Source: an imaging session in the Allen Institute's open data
# A visual cortex that goes quiet when the screen fills with stripes

Drifting gratings are the usual way to make visual cortex fire. In the upper layers of this mouse's primary visual cortex (V1), they mostly stopped it. Of 180 active excitatory neurons, 129 fired less during gratings than in the blank gaps between them, and only 16 fired more. None of 100 different gratings lifted the population to even two-thirds of its level in the gaps.

The silenced cells were not blind. Some answered a small patch of the very stripes that shut them down when shown large. Others waited until a grating had gone and then fired according to what it had been. Meanwhile a minority of cells, mostly in the deeper part of the layer, fired through the silence for a few gratings each. All of this comes from one session in one animal.

## The circuit and the experiment

Layer 2/3 of V1 receives visual signals from layer 4, combines them with input from neighbouring and distant cortex, and passes the result to higher visual areas. Other work has shown that its pyramidal cells are held back by somatostatin interneurons, which pool excitation over a wide area and so respond best to large stimuli (Adesnik and colleagues, 2012). VIP interneurons inhibit the somatostatin cells. They are active during running and are themselves suppressed by high-contrast gratings (Millman and colleagues, 2020). Neither interneuron type was recorded here, so the mechanisms offered below are inferences.

The mouse, a 111-day-old male, made the calcium indicator GCaMP6f in excitatory neurons of the Cux2 line, which labels layers 2/3 and 4. Four sites in V1 were imaged about 9.5 times a second, each at an upper depth (130–140 µm) and a deeper one (250–270 µm), both assigned to layer 2/3 by depth alone. Of 280 detected cell bodies, 180 gave repeated, clear calcium transients, and these are the cells described here. "Activity" means firing as estimated from their calcium signals.

The mouse was head-fixed on a running disc and had no task. For ten minutes it saw small grating patches, a quarter of a second each, at 81 positions. It then saw 1,500 large gratings (probably full-screen; sizes were not logged) at 80% contrast, each lasting 1 s and followed by a 1.25 s gap. These combined four orientations, five spatial frequencies (from coarse stripes at 0.02 cycles per degree to fine ones at 0.32) and five temporal frequencies (1–15 Hz). The mouse ran for 75% of the first 41 minutes and for 2% of the remainder, so the same circuit can be seen in two very different states.

## 1. Large gratings silence most active cells

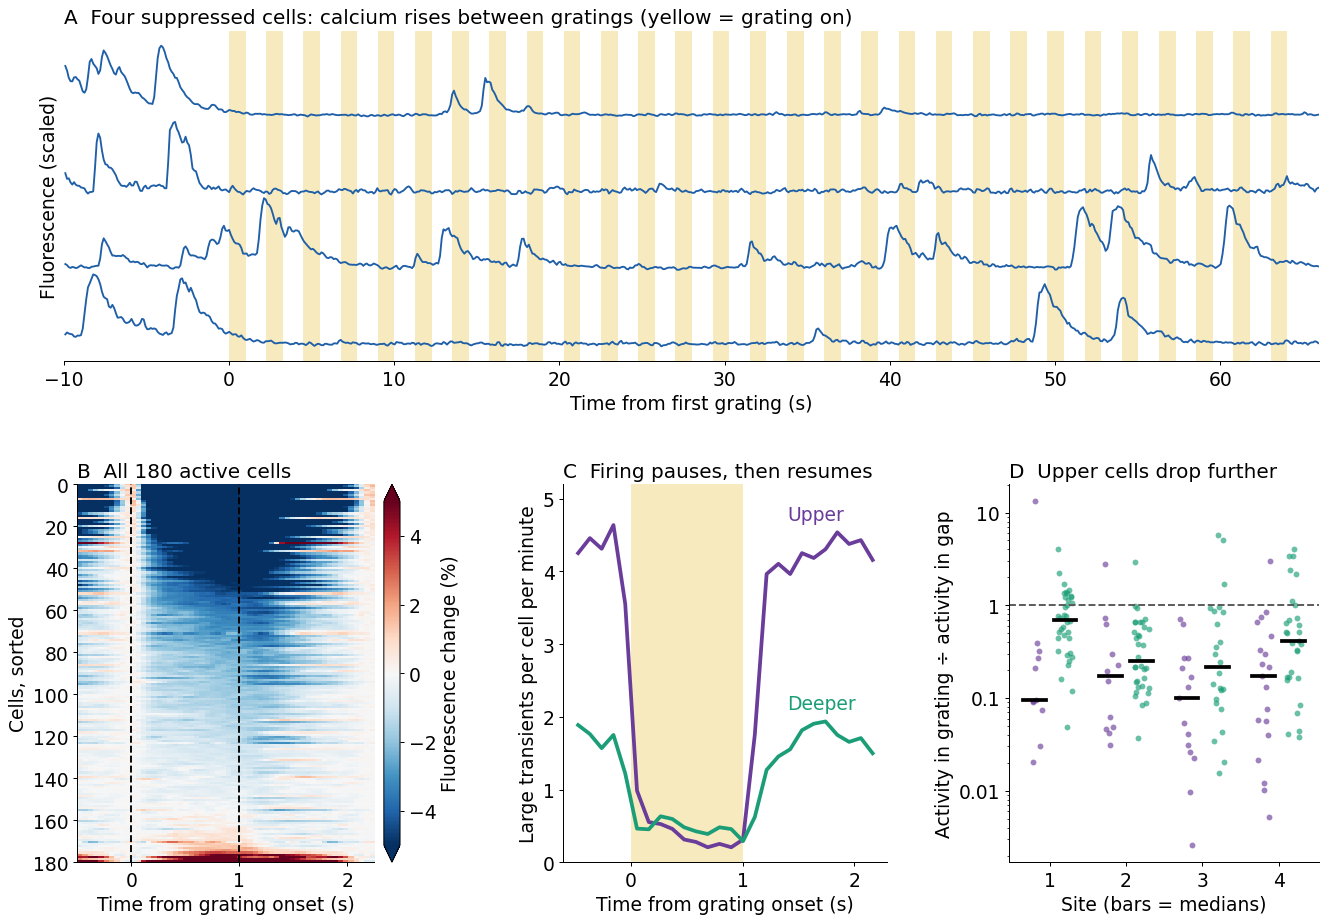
During gratings the population's activity fell to 22% of its level in the gaps. Large calcium transients began 2.5 times per cell per minute in the gaps and 0.4 times during gratings. The fall was under way within about a tenth of a second and lasted as long as the stripes did. Activity was halfway back 0.27 s after they vanished.

A clock error of about a second would produce the same picture, but the clocks agree to about a tenth of a second. Information about which grating was on the screen appeared at its recorded onset and peaked while it was showing, and responses to patches peaked about 0.3 s after theirs. Nor is the difference just a rebound that inflates the gaps. The cells gave 3.4 transients per minute in the ten blank seconds before the first grating and about 2.8 in the presumably blank minute after the last. Gratings push them below their ordinary level.

The suppression was much the same whether the mouse ran or sat still (activity fell to 21% and 24%), and it was equally deep in the first and last thirds of the gratings. The surrounding mesh of axons and dendrites, the neuropil, dimmed too, but the suppressed cell bodies dimmed about six times as much on average (three times for the median cell). Subtracting the neuropil signal in full, a harsh correction, still left 107 cells suppressed against 32 excited.

The activity being silenced was sparse and unevenly shared. In a typical gap about 5% of the suppressed cells gave a large transient. The busiest tenth of all cells supplied half of the gap activity, and the remaining cells dropped less steeply, to 40%.

This result is unexpected. Millman and colleagues found that Cux2 cells in layer 2/3 favour low contrast, but that outright suppression by high contrast was rare among them and common in VIP cells. Their test and stimulus timing differed from these. Still, the excitatory cells of this mouse behaved much as VIP cells do elsewhere. The likeliest cause is that a large grating recruits more inhibition than excitation in most of them.

## 2. The cells that break through lie mostly deeper

Averages over all gratings hide cells that like only a few. In all, 53 cells were driven by some particular grating, meaning that on held-out trials it raised their activity to more than twice the gap level. Twenty-one of them were nonetheless suppressed on average. Driven cells made up 39% of the 123 deeper cells and just 9% of the 57 upper ones, little more than 100 µm above.

Gratings suppressed 86% of the upper cells and 65% of the deeper ones. The median upper cell kept 13% of its gap activity and the median deeper cell 44%, a difference that had the same direction at all four sites. Upper cells also averaged more transients in the gaps, 4.3 per minute against 1.7, but ten very busy cells supplied nearly two-thirds of theirs. The median cell gave about one per minute at either depth.

Much depends on which cells are counted, because fewer upper cell bodies were active enough to qualify (45%, against 80%). Among all 280, including the faint and nearly silent ones, suppression was equally common at the two depths (66% and 64%). Driven cells remained more than twice as common in the deeper planes (33% against 14%), so this is the firmer difference.

In anaesthetised mice, the share of cells that respond to gratings nearly doubles between the top of layer 2 and layer 4 (O'Herron and colleagues, 2020). This session suggests that in a waking animal some of the apparently unresponsive upper cells are being held down. Deeper cells probably get enough direct sensory drive to break through.

## 3. A small patch excites a few cells and quiets their neighbours

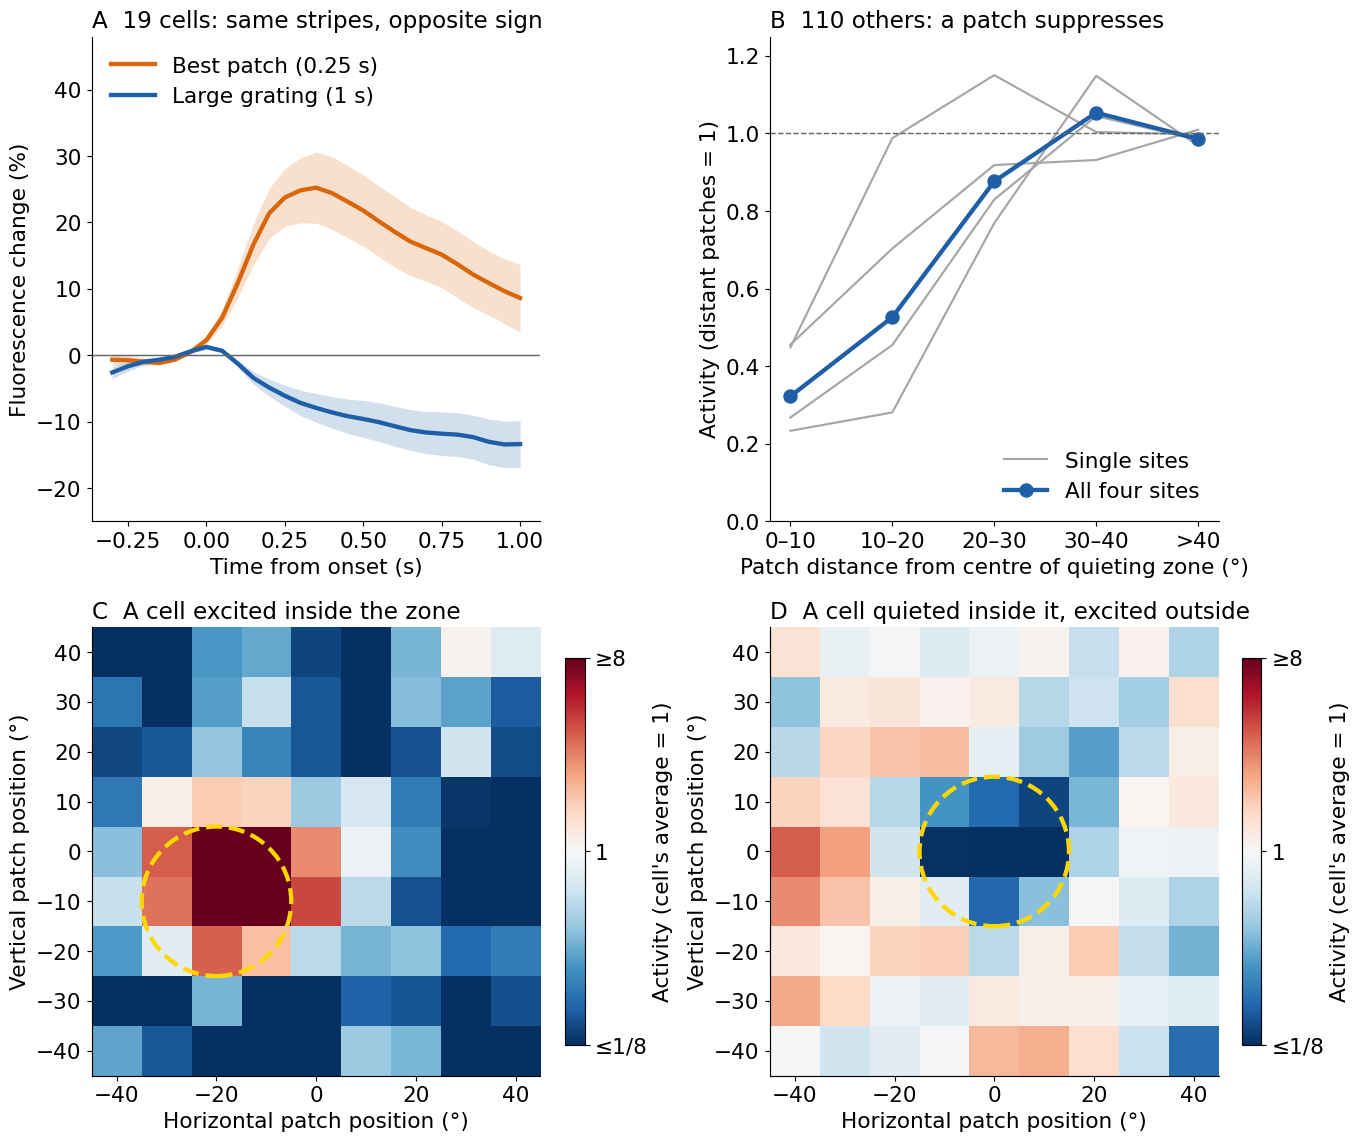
Twenty-six cells were reliably excited by patches at particular screen positions, and 19 of these were among the cells that large gratings suppressed. In those 19, a patch in the best position raised fluorescence by 25% on held-out trials. Large gratings with the same stripe width, speed, contrast and orientations lowered it by 13% (panel A). Of all 26 cells, 25 answered the large version more weakly. The two stimuli came in separate blocks, but the difference remained when only large gratings seen during running were counted, so late-session drowsiness does not explain it.

The other 110 suppressed cells show that a large stimulus is not required. Each site had its own quieting zone on the screen. On held-out trials, a single patch within 15° of the zone's centre cut their activity to 36% of its level during distant patches (22–60% across sites). The effect faded by about 30° (panel B). The zone is probably the part of the screen that the site represents: at three sites patches there excited other cells, and at two they brightened the neuropil.

A patch in the zone (dashed circles) therefore appears to select a few winners (panel C) and quiet the cells around them. But only two of the 19 cells had their best patch there. It typically lay 30° away, and nine of the 19 lost more than half their activity to a patch inside the zone (panel D).

Their reversal of sign is thus not simply classical surround suppression, in which a stimulus spreads beyond an excitatory centre. Many seem to be inhibited from the centre and excited from the flanks, and a large grating covers both. Somatostatin cells may add further inhibition as the stimulus grows.

## 4. Coarse stripes are the most effective silencers

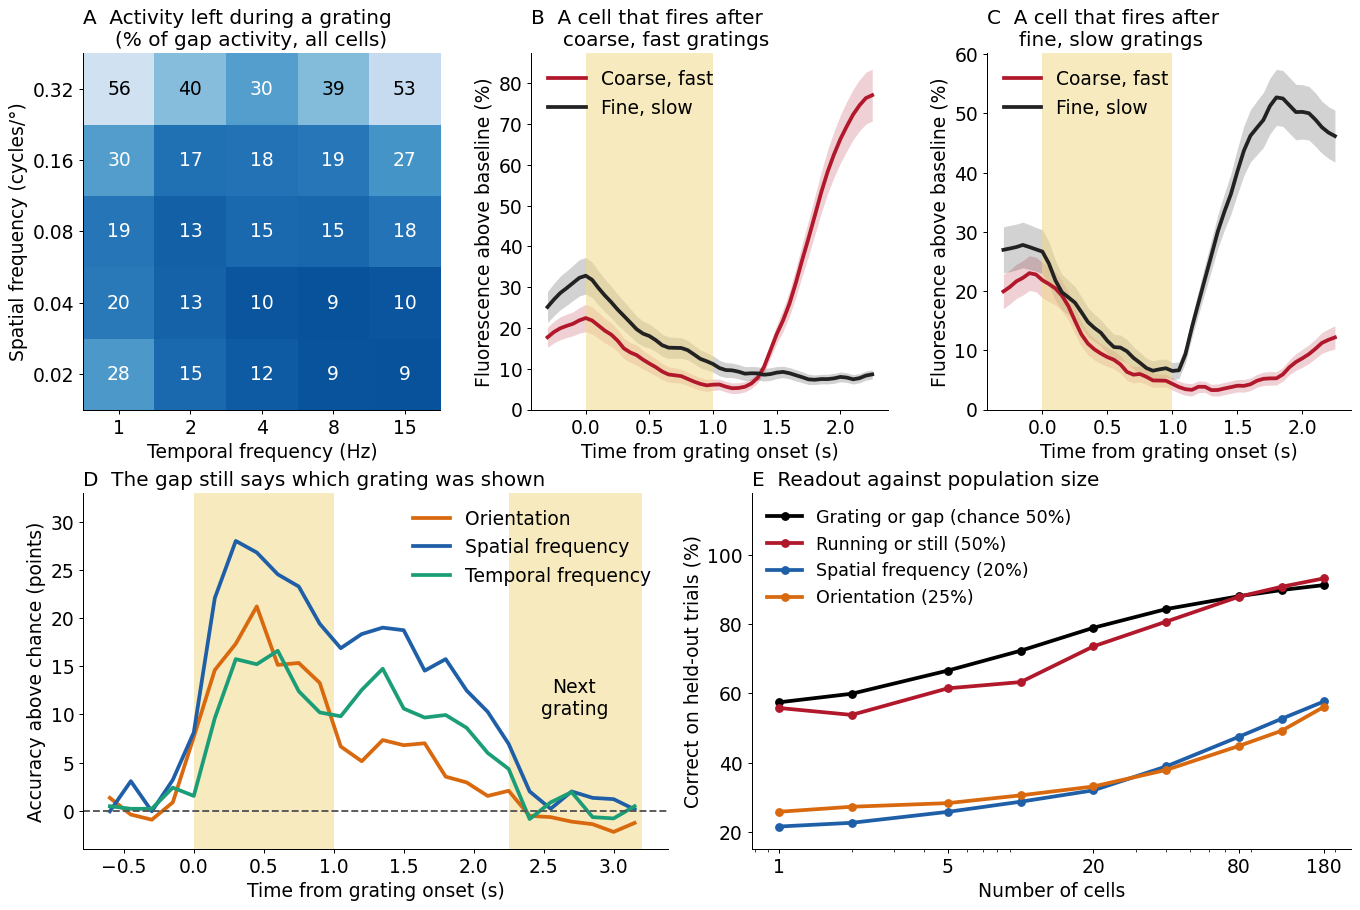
Mouse V1 is generally found to prefer stripes near 0.04 cycles per degree (Niell and Stryker, 2008), and many experiments use that value. Here those stripes left the least activity, about 12% of the gap level, and only 9–10% when they drifted at 4 Hz or faster (panel A). Stripes twice or half as wide left little more (15–16%), whereas the finest left 44%. Coarse stripes also held the cells down for longer: half recovery took 0.35 s after the coarsest gratings and 0.22 s after the finest.

The driven cells favoured the gratings that suppressed least. Of the 53, 19 preferred the finest stripes and 26 the slowest drift, where an even spread would give about 11 each. They were very choosy. The median driven cell exceeded half its peak response for only two of the 100 gratings, although trial-to-trial noise exaggerates such narrowness.

A plausible reading is that inhibition pools the input of many cells and so inherits the common preference for coarse, moving stripes. Cells with unusual preferences then have the best chance of escaping. If so, tuning measured with large gratings partly reflects where inhibition is weak.

## 5. Cells report a grating after it has gone

Firing in the gap was more than a return to rest. In 53 cells it depended on which grating had just ended. (The matching count is a coincidence; most were not driven cells.) One cell stayed quiet through every grating and then fired strongly after coarse, fast ones. Another fired mainly after fine, slow ones (panels B and C). After their favourite gratings, 42 of the 53 exceeded their activity in the longer blank periods, which suggests true after-responses.

From gap activity alone, the spatial frequency of the previous grating could be identified on 44% of held-out trials, against 58% during the grating and 20% by chance. Temporal frequency reached 35% (chance 20%) and orientation 36% (chance 25%). The information lasted through the gap and disappeared when the next grating arrived (panel D). Allowing for running, pupil size and eye position lowered the spatial frequency score to 35%, so behaviour may account for part of it.

Lingering calcium from the earlier response does not explain this. A cell's preferences for stripe width and drift rate in the gap repeated across independent trials (median correlation 0.56) yet were unrelated to its preferences during the grating (0.00). A readout trained on activity during gratings fell almost to chance in the gaps, scoring 23% for spatial frequency. The layer describes a stimulus with one pattern while it is present and with another once it ends.

One guess is that each grating tires a particular set of inhibitory inputs, briefly freeing the cells they normally restrain. Tuned offset signals arriving from the retina or thalamus would serve equally well.

Both descriptions are spread thinly over cells (panel E). Twenty random cells could tell grating from gap on 79% of trials, but named the orientation of a visible grating on only 33%. All 180 cells reached 91% and 56%, and orientation accuracy was still climbing. Together they picked the exact grating out of 100 on 21% of trials.

## 6. Arousal raises activity but does not lift the suppression

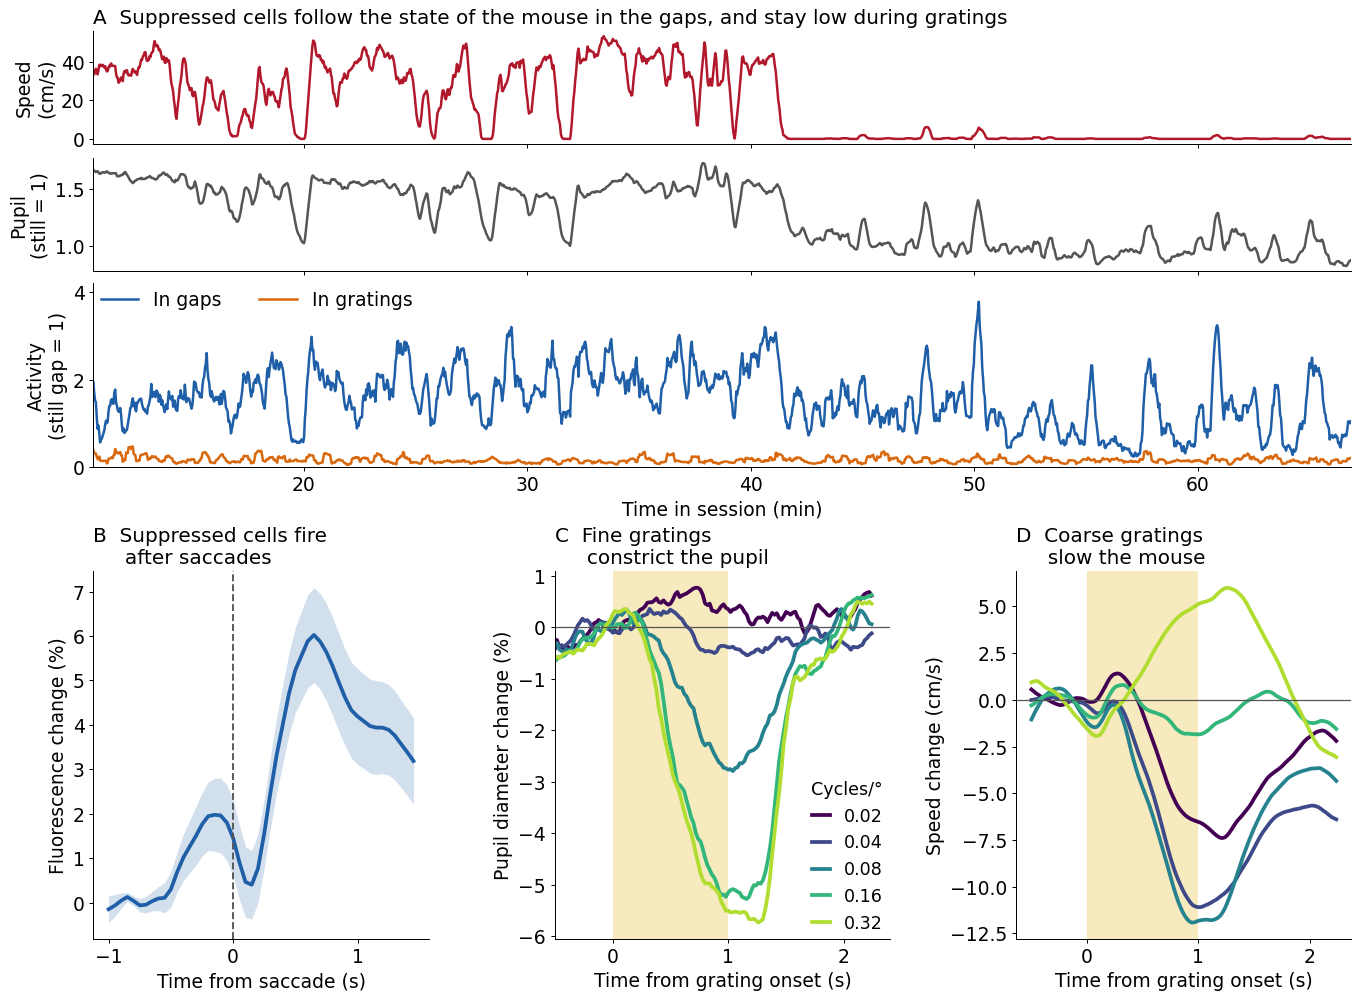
When the mouse ran, its pupil was about 1.5 times wider and the suppressed cells were twice as active in the gaps. This was not slow drift in the recording, because the doubling also appeared between running bouts and pauses within the first 41 minutes. Cells differed: 54 of the 129 more than doubled their gap activity with running, while 24 lost more than half.

During gratings the same cells stayed low in either state. They gained only about 20% with running over the whole session, yet their rare large transients were about four times more frequent in running bouts than in the early pauses. Across all 180 cells, running raised activity 1.6-fold during gratings and 1.9-fold in the gaps.

Running itself was not necessary. In the stationary mouse, gap activity was 1.7 times higher in the quarter of trials with the widest pupil than in the quarter with the narrowest. The late, brief dilations in panel A, some accompanied by small movements, come with surges of firing. Once the mouse was running, more speed added little, and a wider pupil went with slightly less activity. Twenty cells could tell running from stillness on 74% of trials, and all 180 on 93%.

Driven cells gained strongly from running during the stimulus itself. Their response to their best grating was 3.6 times larger, and it rose in 46 of the 53. Spatial frequency could be read on 68% of running trials and 45% of still ones. Arousal thus widened the difference between the few cells that a grating selects and the many that it silences.

Rapid eye movements, or saccades, came about nine times a minute during running and 1.4 times at rest. While the screen held only small patches, the suppressed cells dipped briefly at each saccade and then roughly doubled their activity 0.3–0.7 s later (panel B). Saccades during large gratings added only about a tenth as much activity as saccades in the gaps, although the proportional rise was the same. V1 is known to receive a non-visual saccade signal from the pulvinar (Miura and Scanziani, 2022). Here the mouse also sped up around saccades, and the image shifted on its retina, so the source is uncertain. Saccades were not needed for the main effect, since gaps without them were nearly as active.

These patterns would follow if arousal released the pyramidal cells, perhaps through VIP interneurons, while a strong grating scaled down whatever activity resulted.

## 7. The pupil and the legs respond to different stripes

The gratings changed behaviour even though nothing was asked of the mouse. The finest stripes constricted the pupil by 5.5% within about a second, whether the animal was running or still, and the next finest did nearly as much. Stripes of 0.02–0.04 cycles per degree changed it by less than 0.5% on average (panel C).

Running showed nearly the opposite preference (panel D). From a starting speed of about 41 cm/s, the mouse slowed by 11 cm/s during stripes of 0.04–0.08 cycles per degree (about 2 cm/s of this is ordinary slowing), whereas the finest stripes sped it up by 5 cm/s. Across the 25 combinations of spatial and temporal frequency, those that slowed the mouse most also silenced the cortex most (rank correlation 0.63), even when the silencing was measured with the mouse standing still. The link arose mostly because both followed stripe width.

Neither reaction can be the cause of the suppression. Both began after it, the best silencers barely moved the pupil, and a motionless mouse showed it too. More likely, strong coarse motion independently engages cortical inhibition and a braking response. The constriction could be a reflex to pattern, or a response to a slight brightness error in how the monitor draws fine stripes. Screen brightness was not available to check.

## What this session adds

In this mouse, the active cells of layer 2/3 spent most of their firing on a nearly empty screen, where they reflected arousal, eye movements and the stimulus just past. A large grating replaced that activity with the firing of a few selective, mostly deeper cells.

How general this is remains open. Cells are found by their fluorescence, which favours those that fire large bursts, so 72% suppressed describes the visibly active cells and not every neuron in the layer. Only high contrast and four of the usual eight drift directions were shown, which must undercount the cells that some grating could drive. This mouse line also occasionally shows epilepsy-like activity (one of seven animals in Steinmetz and colleagues, 2017). No such population-wide events were evident here, and the suppressed cells fluctuated almost independently from gap to gap, with mean correlations below 0.02. Recording somatostatin and VIP cells while varying the size and contrast of the same gratings would test the proposed mechanism directly.

